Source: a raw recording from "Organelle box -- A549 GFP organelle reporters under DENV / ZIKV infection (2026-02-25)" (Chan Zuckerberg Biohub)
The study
Live A549 human lung adenocarcinoma cells, each well carrying one GFP-tagged organelle marker, were imaged in 3D every 6 h on a spinning-disk confocal, either uninfected (two replicate wells) or infected with Dengue or Zika virus. The collection allows organelle markers and label-free cell appearance to be compared across conditions.

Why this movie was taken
It is one of 18 uninfected control fields for this marker (wells A2 and B2; this one is B2), alongside 9 Dengue and 9 Zika fields. It was not selected for any event. Left panel: GFP-tagged MAP1LC3B, a marker for autophagosomes, as a maximum projection that may not span the whole cell depth; gamma 0.7, fixed contrast, brightest parts may saturate. Right panel: label-free phase of the same field, one plane, reconstructed from brightfield. Scale 0.352 µm per pixel. Only 4 frames, at 0, 6, 12 and 18 h after the first frame, so cells may move, divide or detach unseen between frames. There is no correction for bleaching, drift or focus. Fields of one well may overlap and are not independent replicates.

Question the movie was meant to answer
Without virus, how are the MAP1LC3B signal and the cells' number, shape and arrangement at each time point, and do they change over 18 h?

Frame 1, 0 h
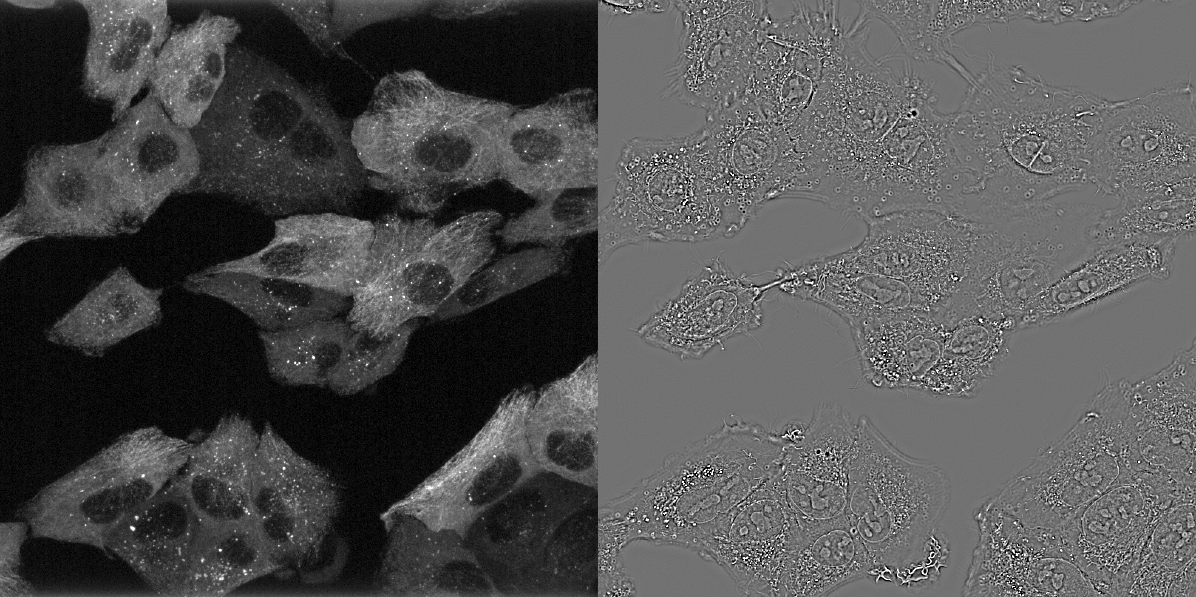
These A549 lung epithelial cells are in a fed-looking, basal state, with most GFP-MAP1LC3B still dispersed in the cytoplasm and only a minority gathered into puncta. In autophagy generally, soluble LC3B is attached to lipid on forming membranes; the resulting autophagosomes enclose cytoplasm, travel along microtubules and fuse with lysosomes, where cargo and inner-membrane LC3B are degraded. Puncta therefore report a standing balance between formation and clearance, not flux, and some may be protein aggregates.

The cells differ in this balance: several in the lower-left island and the central cluster hold many bright puncta, often near the nucleus, while neighbours have few. Diffuse level varies too, from expression or cell thickness. In some cells LC3B also lies along fine filaments running toward the edges, probably microtubules, which LC3 is known to bind. Nuclei hold less signal, and phase shows their nucleoli and the granular cytoplasm around them.

Roughly two dozen flattened cells form subconfluent islands with open substrate between them; one nearly isolated cell touches the central cluster through a thin process. No cell is clearly rounded for mitosis. This uninfected field will show how much autophagy signal and cell arrangement drift without Dengue or Zika.

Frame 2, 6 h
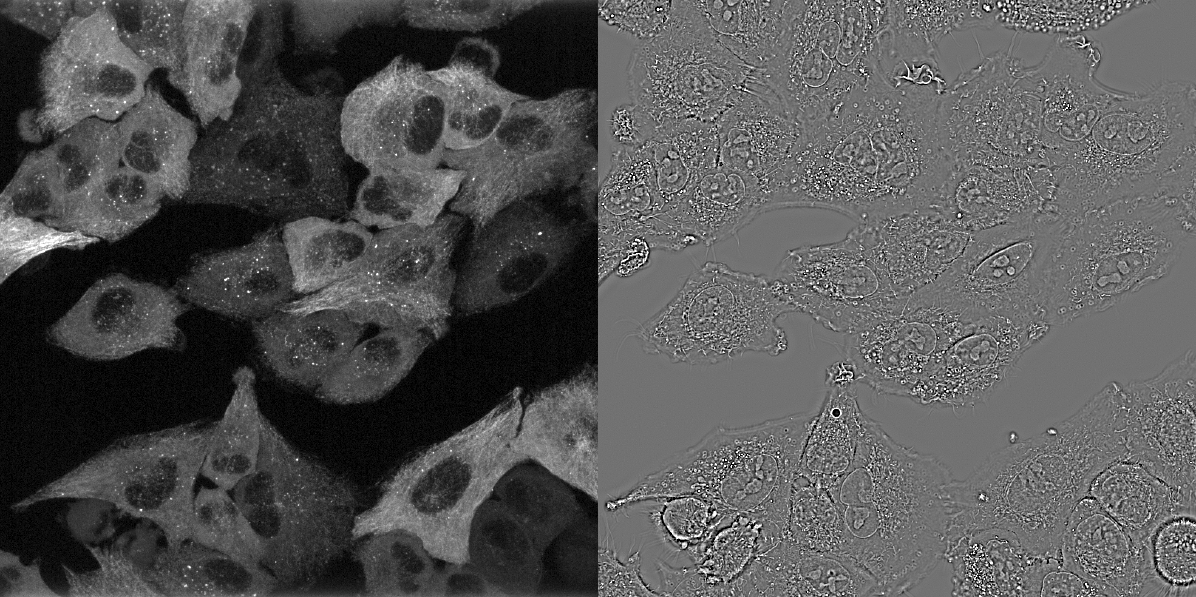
The uninfected cells are dividing and rearranging, with no population-wide shift in autophagy signal: puncta per cell area stay within about a tenth of the 0 h value. Locally they do change. In the lower-left island punctum density falls by more than half, and the same island now holds the clearest signs of division. Two rounded cells lie pressed together at its edge, with smooth LC3B and no dark nucleus, and nearby are two small cells with small nuclei, one drawn out into a blunt tip toward the central cluster. Both pairs are probably newly divided or dividing. In other cell lines LC3 puncta become fewer in early mitosis although flux continues (PMC5129964), so division may contribute to the loss, alongside exchange of neighbours, focus or faster clearance.

Nuclei now number in the high thirties, counting the rounded cells. The upper-left patch that held two has four, in close groups, which suggests unseen division, though immigration is possible. A single round cell at the lower-right edge also lacks a dark nucleus in LC3B, as expected once the nuclear envelope breaks down, but no chromosome plate is visible and it could be detaching.

The nearly isolated cell has spread and meets the central cluster along a wider protrusion. Prominent puncta remain in the left part of that cluster, and filament-like LC3B persists in stretched, bright cells.

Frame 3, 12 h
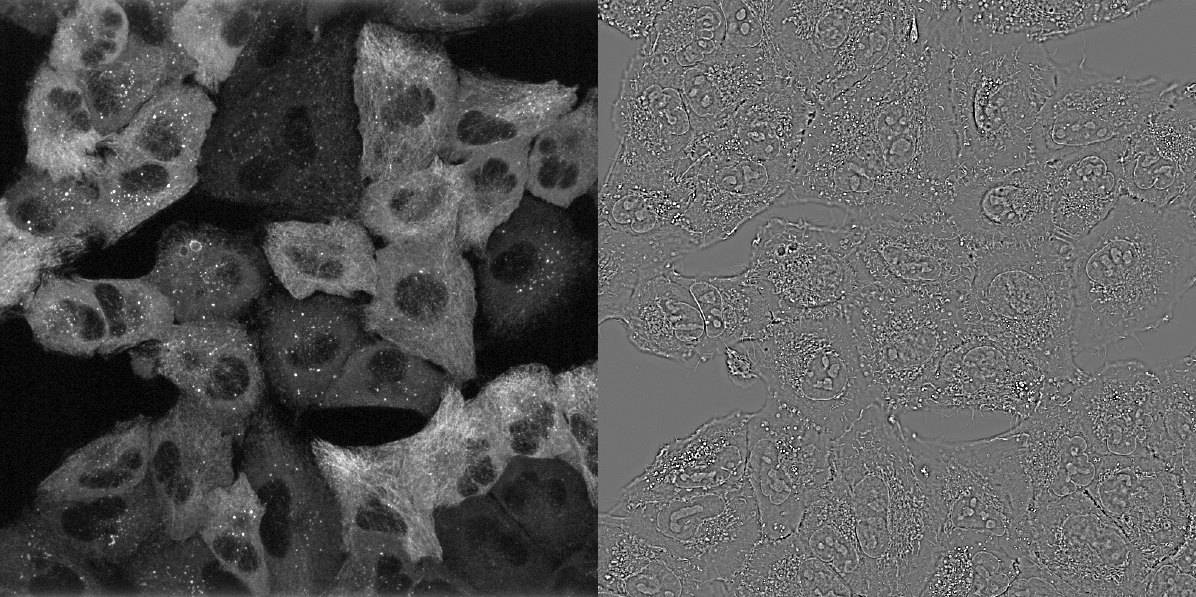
The uninfected cells are closing their gaps, now covering nearly nine tenths of the field, while autophagy signal stays mixed from cell to cell. The central cluster and lower island now meet on the left, and the bright lower-right cells reach toward them, leaving a lens-shaped opening. Spreading, migration and added cells probably all contribute. Slightly over 40 nuclei are visible, only a few more than at 6 h, so cover has grown faster than number in this interval. Two nuclei lie side by side where the nearly isolated cell was. A thin LC3B seam runs between them, so they are probably daughters of an unseen division, although one binucleate cell is possible. The rounded cells at the lower right and in the lower-left island are no longer seen; flat cells occupy those areas, which fits mitotic exit but does not exclude detachment.

Puncta remain common in the dim central pair and its left-hand neighbours. One of these neighbours has two LC3B-ringed vesicles about 3.5 µm across, one rim much brighter than the other, both matched by vacuoles in phase. They are large for typical autophagosomes, so LC3 on an endolysosomal or macropinocytic membrane is possible. LC3B filaments fan into the edge of the spreading bright cells, supporting microtubule binding, probably most evident at high expression.

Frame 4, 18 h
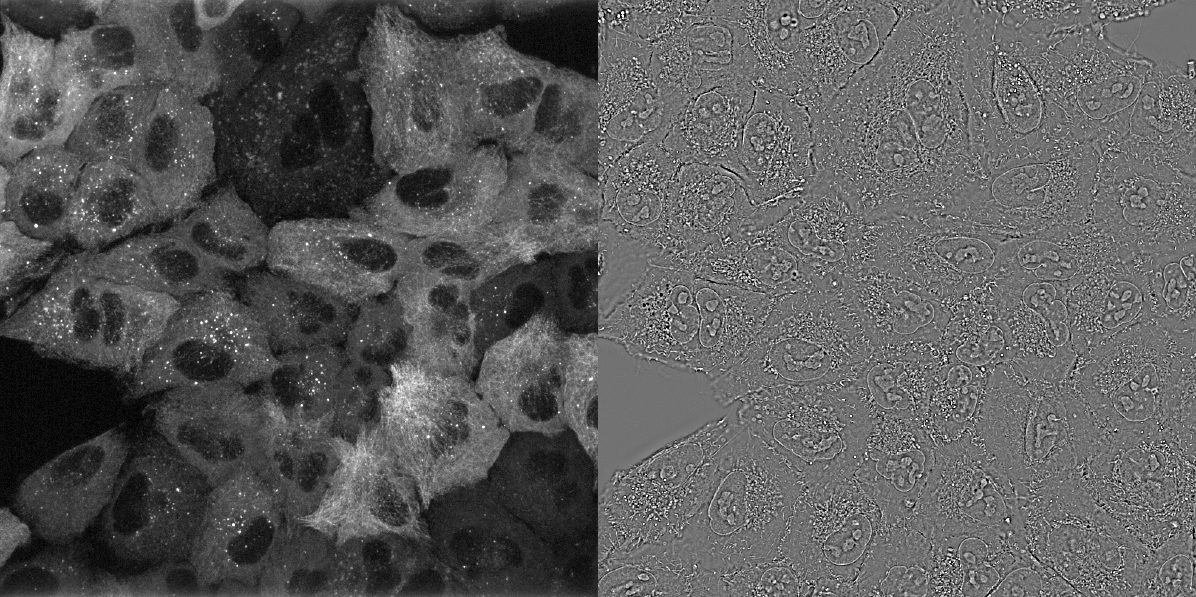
The uninfected A549 islands have merged into a nearly continuous sheet covering about 95% of the field, with no population-wide shift toward LC3B puncta: their number per cell area matches 0 h within a few percent. The lens-shaped opening has closed as bright lower cells met the central cluster, and the main remaining gap lies at the left. Spreading and proliferation probably both contribute: 45 to 50 nuclei are visible, nearly double the start. If proliferation alone supplied them, that would mean a doubling in about a day, but migration across the field's edges cannot be separated from it. Where the dim central pair lay there are now about four smaller, similarly dim cells, suggesting that both divided unseen.

Puncta still differ between neighbours. A left-central cell has many around its nucleus, while adjacent cells have few, and the large LC3B rings are no longer evident, so they were probably transient or have left view. LC3B filaments still splay through the brightest cells and across a nucleus, consistent with microtubules.

The two side-by-side nuclei near the left gap remain together, with puncta and granular cytoplasm on their outer sides. No clear border now separates them, so sister cells still in contact and a binucleate cell are both possible. For the viral comparison, growth and closing of the sheet are the clearest 18 h baseline changes.

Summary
LC3B cycles between a soluble pool and lipid-bound forms on autophagosomes, which in autophagy generally fuse with lysosomes and are cleared. Puncta therefore show the standing balance between formation and clearance, not flux. In these uninfected A549 cells, LC3B stays mostly diffuse from 0 to 18 h, with puncta varying between neighbours and no population-wide shift: about 22 to 25 bright spots per 1000 µm² of cell at every time point. The main change is growth. About 25 flat cells in separate islands at 0 h become nearly 40 nuclei at 6 h, when a rounded cell and a touching rounded pair are probably in or just after mitosis. By 12 h the central cluster and lower island have met, with slightly over 40 nuclei. By 18 h spreading, migration and probably division have produced a nearly continuous sheet of 45 to 50 nuclei, with a main gap at the left. Cell cover rises from about 65% to 95% of the field. Bright cells carry filament-like LC3B throughout, probably along microtubules.

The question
The movie answers this partly. Cell number and arrangement change clearly: nuclei increase at every time point, most between 0 and 6 h, and islands at 0 and 6 h join at 12 h and form a near-sheet at 18 h. Cells stay mostly flat, without widespread rounding or obvious cell loss. Because cover grows with number, area per nucleus falls only modestly overall, though some cells, such as the dim central ones, become much smaller. LC3B remains diffuse with scattered puncta in all four frames, and average signal within cells is nearly steady. Individual cells differ, and puncta in the lower-left island fall by more than half between 0 and 6 h. Small trends cannot be excluded, because bright spots include some filament crossings, cells were not tracked, and bleaching and focus are uncorrected. One field cannot represent the controls: in a sparser uninfected field from the other well the same count falls by nearly half. Steady puncta also do not prove steady flux.

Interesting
1. A large, LC3B-dim cell in the upper centre appears to keep two nuclei at all four time points while neighbours increase. It could be a binucleate, possibly polyploid cell that is not cycling. I am fairly confident of two nuclei, less of its identity and arrest; membrane and DNA dyes with frequent imaging would test this.

2. LC3B filaments are strongest in the brightest cells at every time point. They could be microtubule-bound LC3B, perhaps exaggerated by high expression; LC3 is a known microtubule-binding protein (PMC2843706). Confidence is moderate; tubulin co-labelling, nocodazole and a lipidation-deficient LC3B mutant would separate microtubule binding from membrane signal.

3. Two LC3B rings about 3.5 µm across, with matching vacuoles in phase, are visible in a central-cluster cell at 12 h but not at 18 h. They could be single-membrane LC3 conjugation on endolysosomes or macropinosomes; the V-ATPase-driven form of this needs the ATG16L1 WD40 domain, which autophagosomes do not (PMC11361636). Confidence is low; dextran uptake, LAMP1 labelling, ATG16L1 mutants lacking the WD40 domain and minute-scale imaging would test this.

4. The fall in puncta in the lower-left island coincides with probable divisions there. Fewer LC3 puncta are reported in early mitosis in other cells (PMC5129964). Confidence is low, since cells were not followed; a DNA marker with frequent imaging, with and without a lysosomal inhibitor, would test it.

